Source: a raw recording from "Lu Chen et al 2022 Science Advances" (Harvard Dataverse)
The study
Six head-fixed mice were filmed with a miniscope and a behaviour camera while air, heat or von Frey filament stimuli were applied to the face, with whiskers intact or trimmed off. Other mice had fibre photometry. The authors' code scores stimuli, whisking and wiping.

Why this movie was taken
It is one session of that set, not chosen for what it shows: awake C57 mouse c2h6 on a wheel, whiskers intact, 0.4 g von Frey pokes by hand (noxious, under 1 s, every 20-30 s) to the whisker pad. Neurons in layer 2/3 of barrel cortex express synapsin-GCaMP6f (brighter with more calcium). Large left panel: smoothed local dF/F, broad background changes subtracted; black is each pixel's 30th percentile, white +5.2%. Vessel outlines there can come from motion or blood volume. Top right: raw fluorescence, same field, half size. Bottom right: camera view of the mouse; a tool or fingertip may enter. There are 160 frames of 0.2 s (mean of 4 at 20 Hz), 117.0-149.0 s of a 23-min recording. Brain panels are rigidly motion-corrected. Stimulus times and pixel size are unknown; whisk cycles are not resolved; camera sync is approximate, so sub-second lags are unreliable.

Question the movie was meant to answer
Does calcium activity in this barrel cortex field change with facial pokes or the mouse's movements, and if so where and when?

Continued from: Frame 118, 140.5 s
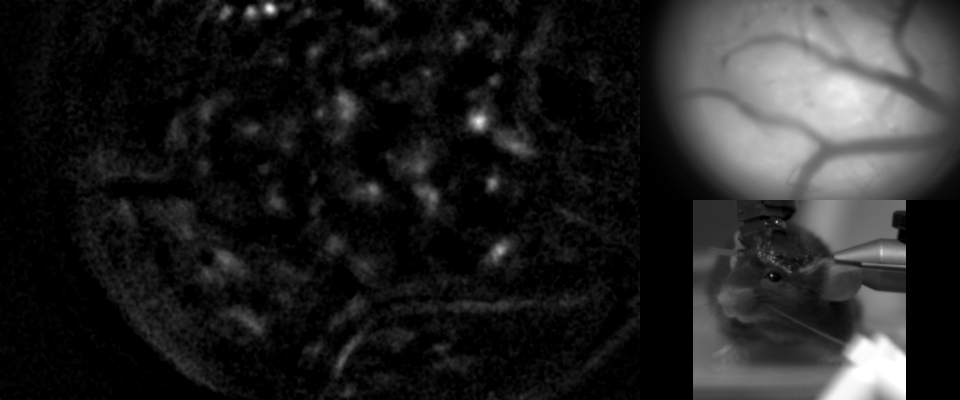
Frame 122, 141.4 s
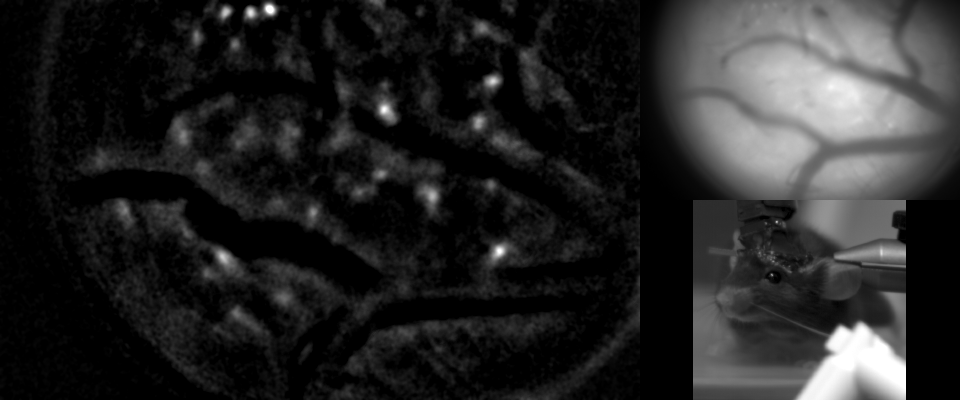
The regional response widens as the filament creeps toward the whisker pad, still without clear evidence of a skin poke. Below the lower vessel's thin end raw fluorescence peaks about 11% up at 140.7-140.9 s, and a second rounded area, between the thin ends of the two long vessels, brightens by about 7% at 140.9 s. Tissue toward the trunks gains less and then falls back. Two neighbouring areas rising one after the other fits input from more than one whisker or spread between adjacent columns, but barrel borders are not marked here.

Just above the middle of the upper vessel, a compact spot, probably one cell body, is faint at 140.9 s and climbs to 141.4 s. Near the upper right branch, another strengthens from 140.7 s while the bright cell below it dims. The row at the upper edge and the cell above the lower vessel's trunk stay raised.

The filament stays straight. The eye is still narrowed at 140.7 s and reopens by 140.9-141.2 s, so the narrowing was brief. Forepaws blur and the hindquarters extend, so movement or arousal may also recruit cells. Both vessel trees darken by 141.4 s as the lower trunk widens by about 5%. Dilation or fuller vessels, with some displacement, probably adds to the darkening, though local calcium is also raised.

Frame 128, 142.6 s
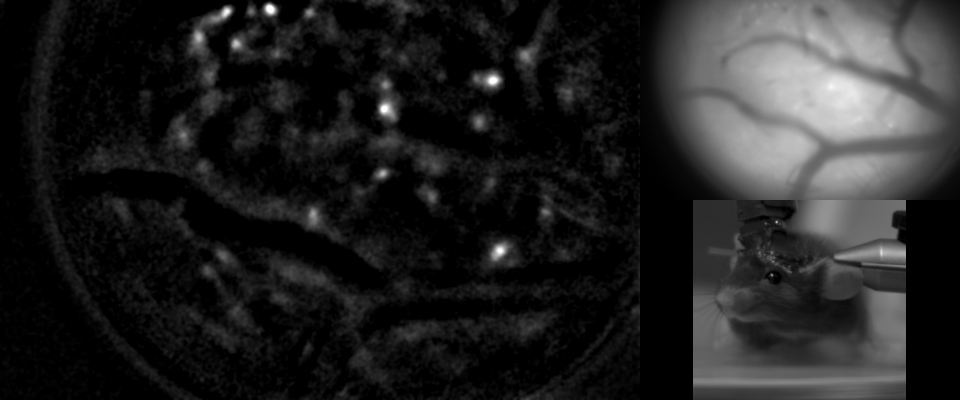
The second poke probably lands now, and layer 2/3 responds both in selected cells and over whole areas of tissue. The mouse's eye narrows at 141.6 s and squints firmly at 141.8 s as the hand pushes in and the filament swings lower and seems to bend. The eye starts to reopen as the hand withdraws at 142.0 s, repeating the brief protective response of the first poke.

The rounded area between the thin ends of the long vessels, which had slackened to about 6%, climbs again to about 8% at 141.8 s and then fades. Tissue at the upper edge follows and is highest at 142.4-142.6 s, after the hand has gone, so its drive could be released whiskers, whisking, movement or spread from the first area. Around 141.6-142.0 s, two cells just below the upper-edge row, one between the long vessels and one bordering the lower vessel gain calcium. Near the upper right branch, a cell already active before the squint climbs further until about 142.6 s. Touch or nociceptive input could add to these rises, but the mouse also shifts its body and forepaws, without a visible wipe. The cell above the upper vessel had risen earlier, so its persistence is weaker evidence for a poke response.

By 142.6 s the areas below and between the vessels are fading. The upper vessel loses much of its darkening while the lower stays dark, so uniform dilation alone cannot explain both.

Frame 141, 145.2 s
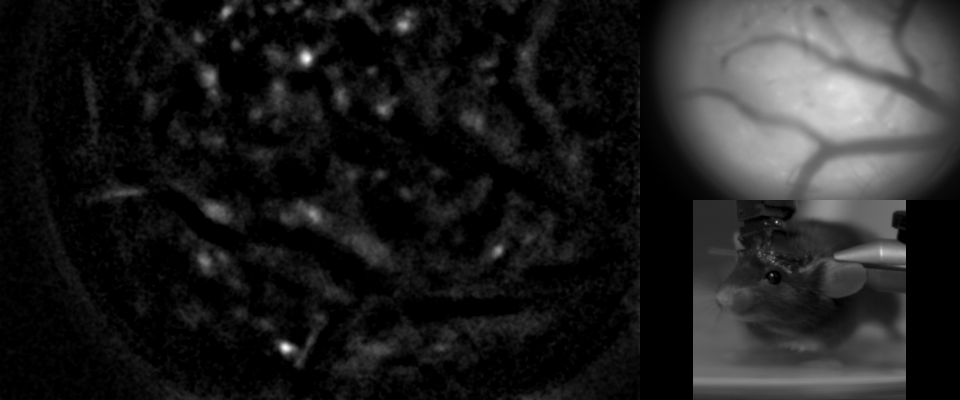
Layer 2/3 activity hands over from the poke-period cells to late ones as the mouse walks with no filament or clear wipe visible. The cell above the upper vessel and the one near the upper right branch dim after about 143.0-143.4 s, while the one bordering the lower vessel fades more slowly, probably from continued firing or slow calcium clearance. Between the long vessels, a spot peaks around 143.0-143.4 s. Another near the upper edge follows at 144.0 s. Beside the lower vessel's fork, a compact spot, probably one cell body, emerges by 144.0 s and stays bright to 145.2 s, when a new cell lights up below the upper edge. Two to three seconds after the squint, these late rises fit stepping, arousal or ongoing activity better than touch.

The regional response is gone: raw fluorescence falls about 7% across the field between 142.6 and 144.0 s, and both vessel trees darken strongly, as after the first poke. A shared neuropil calcium rise cannot explain darkening while the tissue dims. Calcium clearance and more blood, which absorbs the fluorescence, are likelier. Displacement also contributes, both here and when the outlines break up by 145.2 s as the body stretches.

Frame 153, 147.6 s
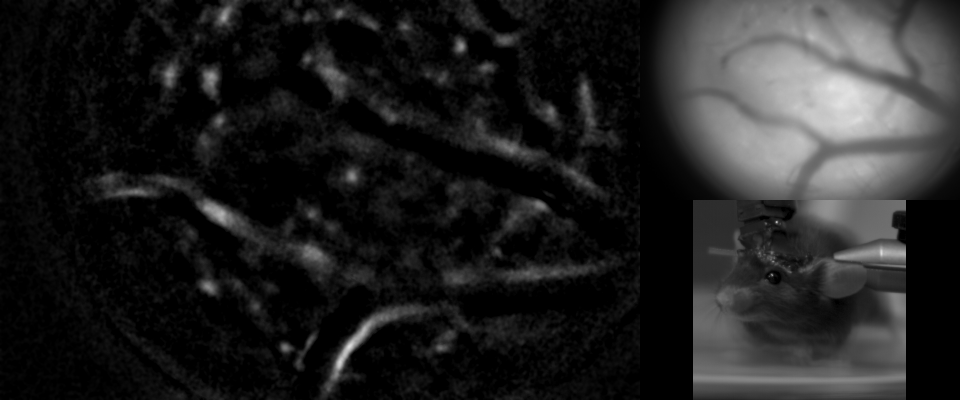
Layer 2/3 activity keeps passing between cells four to six seconds after the second squint, with no filament or clear wipe visible. The cells below the upper edge and beside the lower vessel's fork hold their calcium until about 146.0 s and then fade, as expected when firing slows. The cell bordering the lower vessel climbs again, peaking around 145.6-146.0 s, probably from renewed firing. A site farther along between the vessels peaks at about 146.4 s, as does a close pair below the lower vessel's other branch, strongest around 146.4-146.8 s. By 147.2-147.6 s a new compact spot, probably one cell body, emerges between the long vessels as these fade.

The mouse stretches by 146.0-146.4 s and gathers by 147.6 s, so stepping or arousal may recruit some cells, but the staggered peaks also fit ongoing cortical activity. As it gathers, both vessel trees gain a bright flank beside a dark one, strongly favouring brain displacement over dilation or neuropil calcium here.

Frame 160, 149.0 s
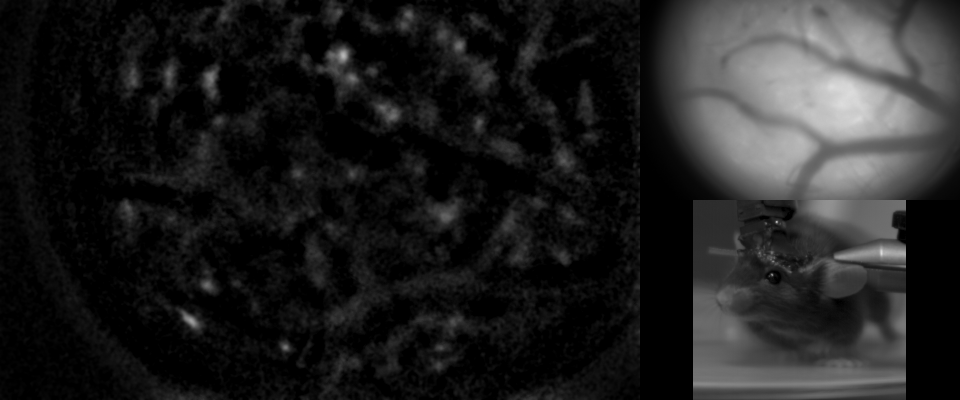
Layer 2/3 activity moves to yet another set of cells six to seven seconds after the second squint, as the mouse stretches and gathers with its eye open and no filament or clear wipe visible. Between the long vessels, the recently active cell dims from 148.0 s, while a site farther along emerges by then and stays raised. A compact spot beside the upper vessel strengthens through 148.8 s, joined by another nearby. Below the lower vessel, a new spot, probably one cell body, appears by 148.6 s and is bright at 148.8-149.0 s, as its neighbour softens.

Most bright vessel edges vanish by 149.0 s, fitting displacement as posture changes. The broad spot on the lower vessel fades with them, so its neuronal origin is doubtful.

Across the movie, single cells turn over whether or not the filament is near, so their timing says little about touch. Bounded areas of tissue behave differently: their strongest rises all came while the filament was at the whiskers or within about a second of its withdrawal. Whisker contact is the simplest explanation, but two approaches, both with body movement, cannot separate it fully from arousal, or nociceptive from light touch.

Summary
Layer 2/3 barrel cortex neurons combine whisker and facial input with movement and arousal signals, and their GCaMP6f brightens when firing admits calcium. Throughout the movie a few scattered cells were active at a time, and the active set kept changing, with or without a filament.

Two larger responses stood out in the raw fluorescence, where shared calcium is not subtracted. As the filament reached the whisker pad, tissue between the converging vessel trunks and around the lower vessel's branch brightened from 121.6 s, by up to about 8%. This was already at its height when the filament bowed and the mouse squinted (122.6-122.8 s). At the second approach a different area, below the lower vessel's thin end, rose from about 140 s to 11% at 140.7-140.9 s. The area between the vessels' thin ends followed (about 8% at the squint, 141.8 s), then the upper edge (142.4-142.6 s).

A small group of cells between the long vessels joined at the first squint and several more at the second. After each poke the whole field dimmed by 7-9% and vessels darkened (by 124.4 and 144.0 s), probably from calcium clearance and increased blood volume, with some brain displacement. Cell turnover continued during stepping to 149.0 s.

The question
Yes for the filament's arrival, less clearly for the poke itself. Bounded areas of the field rose at 121.6-123.2 and 140.1-142.8 s. The strongest regional contrast of the whole 32 s falls only within these periods, although the mouse was moving through most of the movie. In the same mouse with whiskers trimmed, filament approaches gave no comparable patch while the filament was in view, and weaker patches came mostly at other times, which points to whisker deflection as the main drive. The two approaches engaged different areas, so the response is not in one fixed zone.

Each response began 1-1.5 s before the filament visibly bent, too long for the approximate sync to explain. Noxious force is therefore not needed to start it and added little to the first; some cells and areas did rise at the second squint (141.6-142.6 s). Single cells do not answer the question: comparable numbers switched on without touch. Stepping accompanies many of their rises, but their differing times match no single movement. Only two approaches, unresolved whisker contact and one trimmed control limit the claim.

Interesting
1. Different areas led in the two approaches: the trunk tissue first (121.6-123.2 s), then the tissue below and between the vessels' thin ends (140.1-142.0 s). The filament may have met different whiskers, each with its own column. I am confident of the areas, not of the barrels. Deflecting single whiskers to map this field, then tracking which whiskers the filament touches, would test it.

2. Close neighbours between the long vessels became active together or in turn without touch (128.5-134.3 s). They may share local input or recurrent connections. I am confident of the staggering but not of any link. Correlating cells across the full session against time-shuffled traces, then stimulating single cells optogenetically, would test it.

3. The field dimmed and vessels darkened after both pokes (123.2-124.6 and 142.6-144.0 s). Because the tissue dimmed too, rising neuropil calcium is not the cause. Blood volume, calcium clearance and displacement remain, in unknown proportion. Imaging a calcium-insensitive wavelength and vessel diameter alongside GCaMP6f, with running matched between poke and no-poke periods, would separate them.

